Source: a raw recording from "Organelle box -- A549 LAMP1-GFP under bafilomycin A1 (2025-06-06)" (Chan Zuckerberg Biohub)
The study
Live human lung adenocarcinoma A549 cells, GFP-tagged at the endogenous LAMP1 (a lysosome marker), were given bafilomycin A1 (5 or 50 nM), a blocker of lysosomal acidification, or the vehicle DMSO, 3 h or 20 h before the first frame. There are nine fields per condition.

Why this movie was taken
It is one field of the vehicle control (well 04; uninfected, DMSO 3 h before the first frame), filmed for comparison with the drug-treated wells. Top left: LAMP1-GFP. Top right: brightfield, one plane. Bottom left: nuclear stain. Bottom right: merge, GFP green and nuclei magenta. Spinning-disk confocal; 0.349 µm per pixel; only 4 frames, at 3, 4.65, 5.65 and 6.65 h after treatment, so cells can move, divide or detach unseen between frames. GFP is a maximum projection that may not span the whole cell depth. Fluorescence is reduced in size and shown with gamma 0.7 at fixed contrast; the brightest parts can saturate. Bleaching, drift and focus are not corrected. Fields of one well may overlap. The recording was not chosen for what it shows and may be uneventful.

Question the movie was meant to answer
What do the number, size, brightness and position of LAMP1-GFP structures look like in vehicle-treated cells, and do they change over these hours?

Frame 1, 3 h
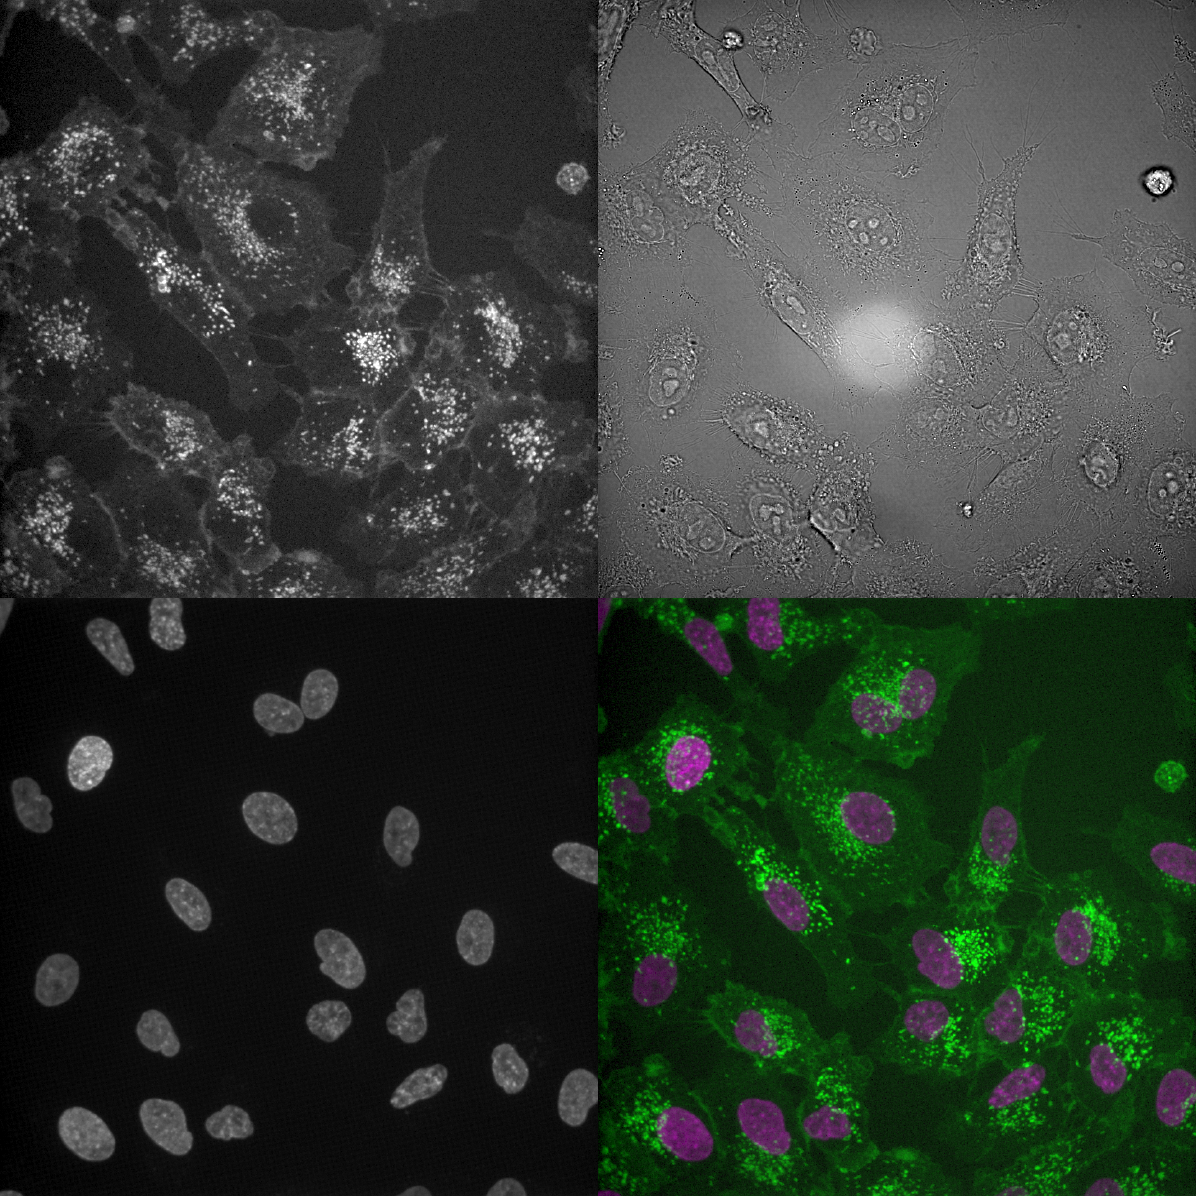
These A549 cells sort LAMP1, a glycoprotein of the limiting membrane, mainly to late endosomes and lysosomes, so the tag reports where that membrane is, not how acidic the lumen is. In working lysosomes, the V-ATPase pumps in protons to activate hydrolases. Bafilomycin blocks that pump, and in other work often leaves lysosomes swollen, with undegraded cargo. This well received only DMSO, so it shows how much the lysosome population varies and drifts on its own.

At 3 h, the cells hold many small, separate LAMP1 structures, densest beside the nucleus and sparser toward the edges. Dynein carrying lysosomes toward the microtubule-organizing centre, opposed by kinesins, would probably produce this pattern. Cells differ: one with an indented nucleus packs its lysosomes into a tight cap, while its large, flat neighbours spread theirs widely around the nucleus. Faint LAMP1 along cell margins and thin processes suggests a small pool at the plasma membrane, as known from other cells.

The cells are mostly spread and in interphase, with smooth or lobed nuclei and clear nucleoli. One broad cell appears to contain two nuclei, either binucleate or closely apposed sisters. A small, rounded LAMP1-positive body without nuclear stain is probably a dead-cell remnant. No cell is visibly in mitosis.

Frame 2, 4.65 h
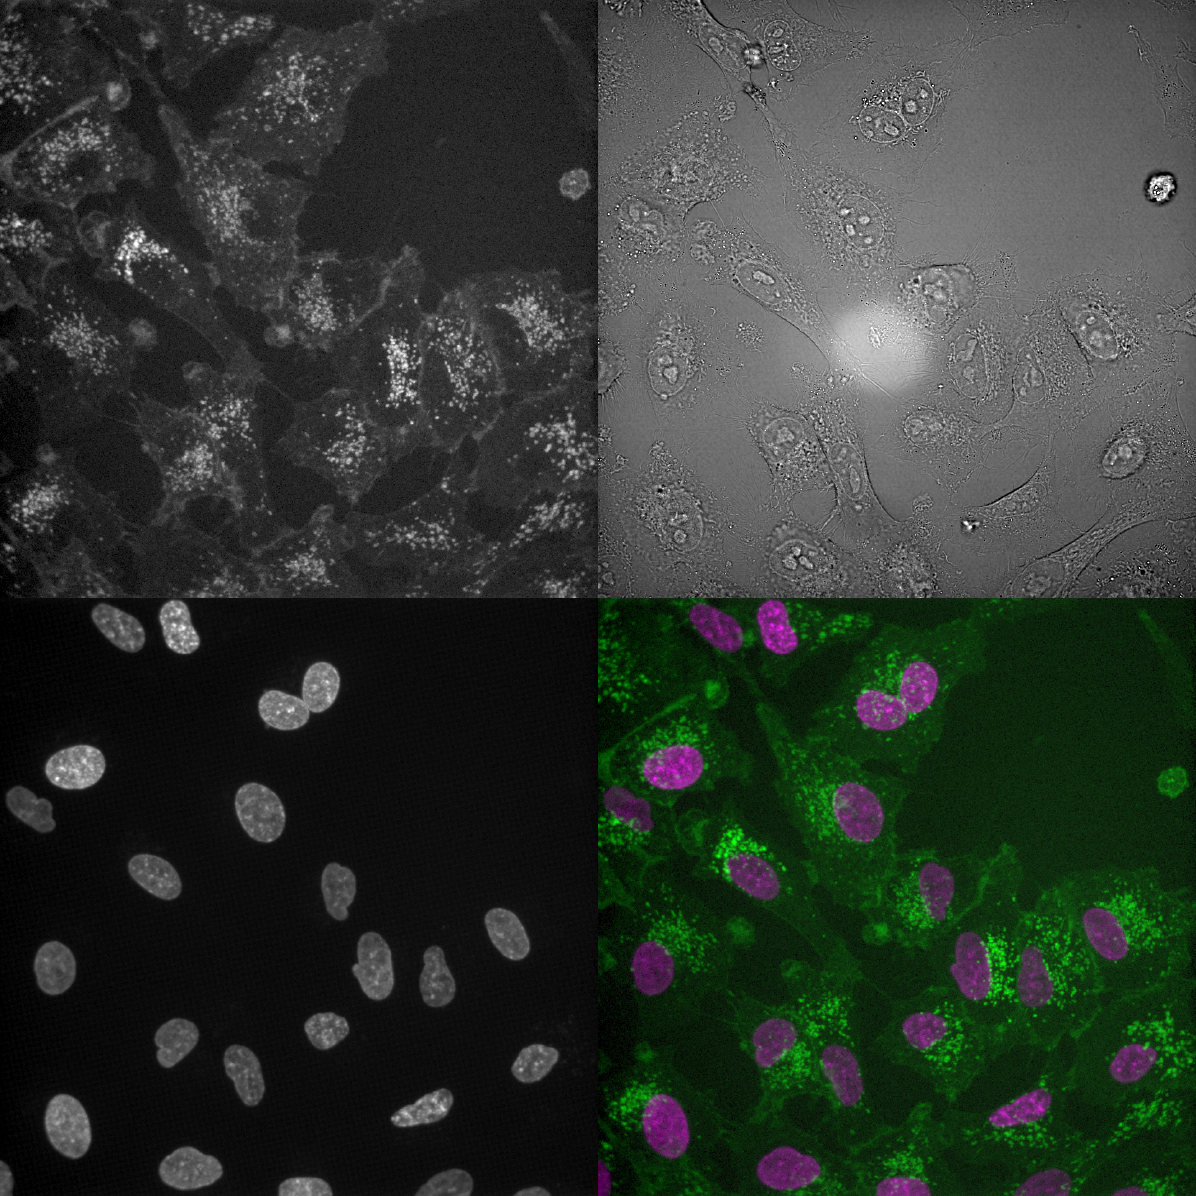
These vehicle-treated cells are migrating and repositioning their lysosomes without visibly changing lysosome size; LAMP1 structures remain small and mostly separate. Nuclei shift by about 7 µm at the median, and several by 12-18 µm. In the elongated cell, lysosomes that stretched past the nucleus along a 35 µm band now form a cap of about 23 µm ahead of it, on the side toward which the nucleus moved, with the long tail nearly empty. Dynein pulling them toward a repositioned microtubule-organizing centre would explain this, though the centrosome is unmarked. The cell with the indented nucleus did the reverse, its compact cap loosening into a band along the nucleus.

The tapered cell withdrew its long process and became compact, its nucleus travelling about 29 µm away from it, probably through actomyosin contraction of its rear. The paired nuclei have stayed together within one cytoplasm, favouring a binucleate cell over separate sisters. Several nuclei stain more strongly, perhaps from continued dye uptake or a focus shift; none shows mitotic chromosomes. So lysosome position varies over these hours even without bafilomycin, while size looks stable.

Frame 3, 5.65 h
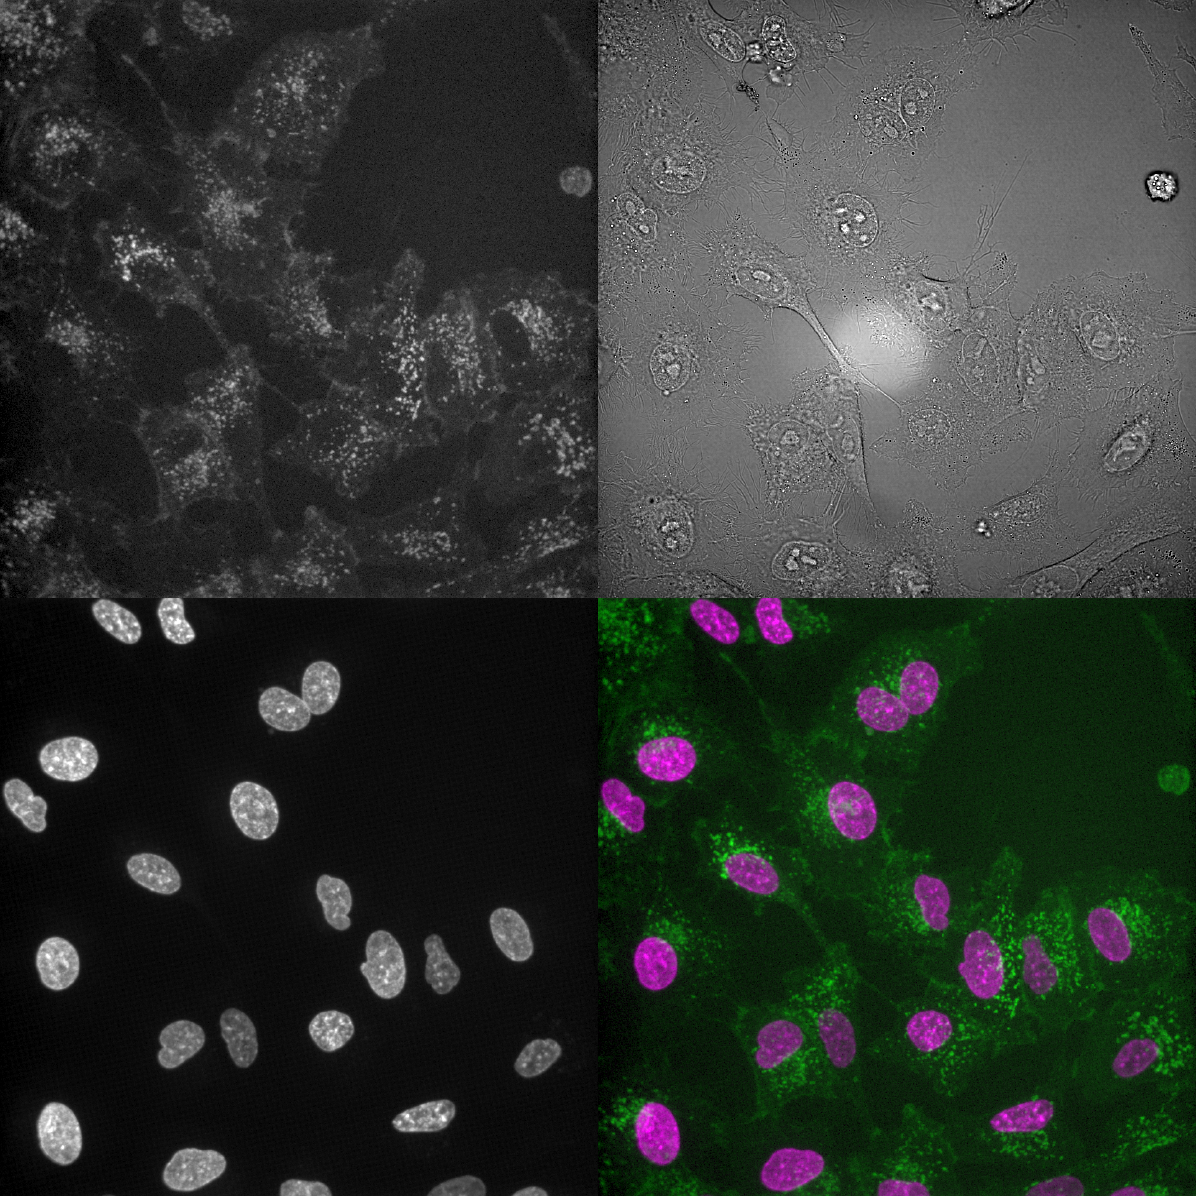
The vehicle-treated cells have slowed while still rearranging their lysosomes. Nuclei shift by only about 2 µm this hour at the median, half the previous pace, and many cells now show spiky margins and fine fibres on the substrate, as if spread edges were retracting; a lower focal plane may make the fibres clearer. One exception is the cell beside the kidney-shaped nucleus, whose own nucleus moves 13 µm.

LAMP1 structures stay mostly small and separate, with no obvious swelling. In the cell with the indented nucleus, the band beside the nucleus stretches from about 22 to 36 µm, into a column reaching a protrusion. Kinesin-driven transport along microtubules could do this, though the extending cytoplasm may also carry the lysosomes. Its neighbour with the small, rounded nucleus also scatters its lysosomes more widely. The elongated cell keeps its cap, on the side of the nucleus opposite a tail that has narrowed to a thin stalk; it is probably polarized, with its rear contracting.

LAMP1 signal is weaker almost everywhere, in the dead-cell remnant by about as much as in the cells, so bleaching or weaker detection is likelier than lysosome loss. Nuclear stain rises in most cells, favouring continued dye uptake. None shows mitotic chromosomes.

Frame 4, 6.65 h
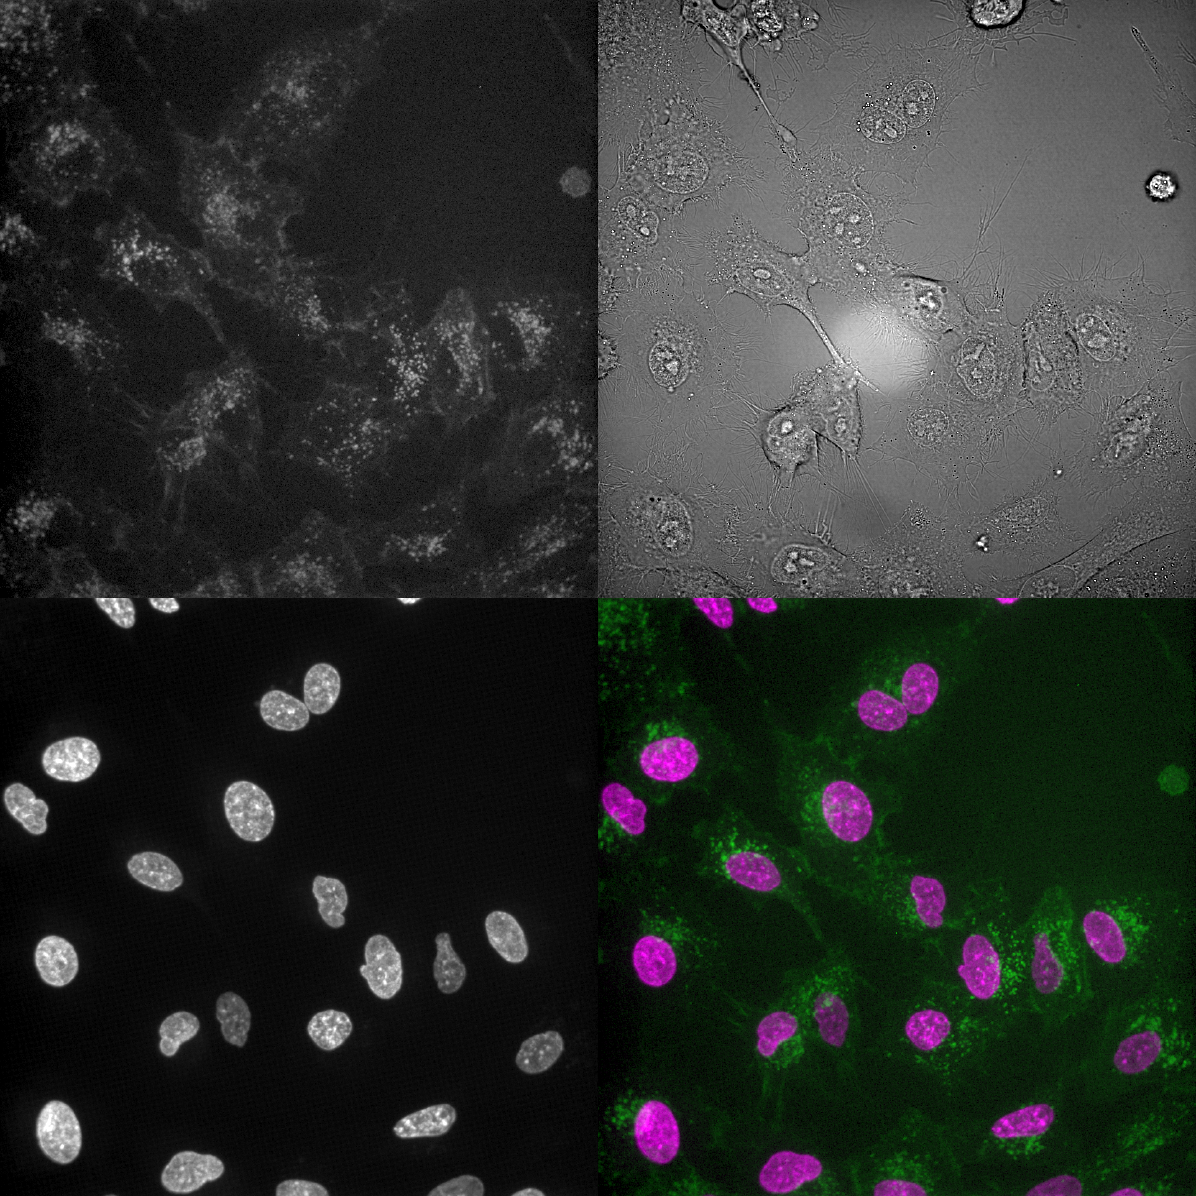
Several vehicle-treated cells contract over this hour, and their lysosomes crowd inward with them, while migration nearly stops: nuclei shift by about 1 µm at the median. The cell with the kidney-shaped nucleus pulls in its spread margin, leaving fine, faintly LAMP1-positive retraction fibres, and its lysosomes pack into the nuclear notch. Its partner withdraws its tail, leaving long straight fibres. Actomyosin contraction with adhesion release would explain this; the shrinking cytoplasm could crowd lysosomes without extra dynein transport. At the upper edge of the field, two adjacent cells also shrink and bleb, one drawing its tail into a thin stalk. The cell with the indented nucleus withdraws its protrusion, and its lysosome column shortens from about 36 to 24 µm, so the outward spread was reversible. In its compact neighbour, the flask-shaped nucleus narrows further at the neck, probably squeezed by the cytoskeleton.

The elongated cell keeps its stalk and its lysosome cap, which has not spread. A rounded cell at the top edge has a bright nucleus, too cropped to judge for mitosis.

LAMP1 dims to about half its 3 h level, again equally in the dead remnant, so this is not evidence of lysosome loss. Across 3-6.65 h, lysosomes stay small without obvious swelling, while their position shifts with cell shape.

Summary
Late endosomes and lysosomes carry LAMP1 in their limiting membrane, and in other cells dynein gathers them near the nucleus while kinesins move them outward (kinesin-1 through Arl8 and SKIP, PMC3240744). At 3 h, these vehicle-treated A549 cells held many small, mostly separate LAMP1 structures, densest beside the nucleus, in patterns from tight caps to broad scatter. By 4.65 h, the elongated cell had gathered its lysosomes ahead of its nucleus, while the cell with the indented nucleus had opened its cap into a band. At 5.65 h, that band stretched into a protrusion, and the elongated cell's tail had thinned to a stalk. By 6.65 h, the protrusion had withdrawn and its lysosomes had regathered, while the cell with the kidney-shaped nucleus had contracted, crowding its lysosomes into the nuclear notch. Lysosome position therefore followed cell shape, probably through both motors and cytoplasmic flow. Meanwhile the cells nearly stopped migrating: median nuclear speed fell from about 4 to 2 to 1 µm/h. LAMP1 signal fell throughout and nuclear stain rose. No division was clearly seen.

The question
Partly answered. In vehicle-treated cells, LAMP1 structures are numerous, small and mostly separate. Isolated ones measure about 1 µm across in all four frames, with no obvious swelling, although resolution hides modest changes. They concentrate beside the nucleus at every time, and individual cells compact, disperse or elongate this cluster. Pooled over the field there is only a small inward shift, from a median of about 12 to 11 µm from the nearest nuclear centre, mostly after 4.65 h as cells contract; two other fields of the same well shift similarly. LAMP1 brightness falls to about half, but the dead-cell remnant falls in step, so bleaching or weaker detection probably explains most of it. Allowing for that dimming, the count of resolvable structures is steady to 5.65 h (about 1,100 in the field) and about 15% lower at 6.65 h, when contraction, crowding and blur could hide some. Absolute number per cell stays uncertain. Any bafilomycin effect requires the drug-treated wells, compared at matched times.

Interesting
1. The indented-nucleus cell extends its lysosomes into a protrusion by 5.65 h, then regathers them by 6.65 h. Lysosomes may be supplied to protrusions, or simply carried by cytoplasm. The redistribution is fairly certain; the cause is not. Minute-scale tracking with labelled microtubules, with and without kinesin-1 or Arl8b knockdown, would separate these.

2. The cells slow about fourfold while spiky margins spread and some cells contract; two other vehicle fields of this well slow alike. This could be stress from light, dye, DMSO or the stage environment, and would mean the late control is not fully undisturbed. The slowing is clear; stress is a guess. Fields imaged only at 3 and 6.65 h, with and without dye or DMSO, would test it.

3. The probable binucleate cell keeps its densest lysosome cluster near the cleft between its paired nuclei in all four frames, looser after 3 h and hazy at 6.65 h, perhaps from focus. Its centrosomes may be clustered into one organizing centre. Binucleation is likely, shared organization moderately so. Staining the plasma membrane and pericentrin would test both.

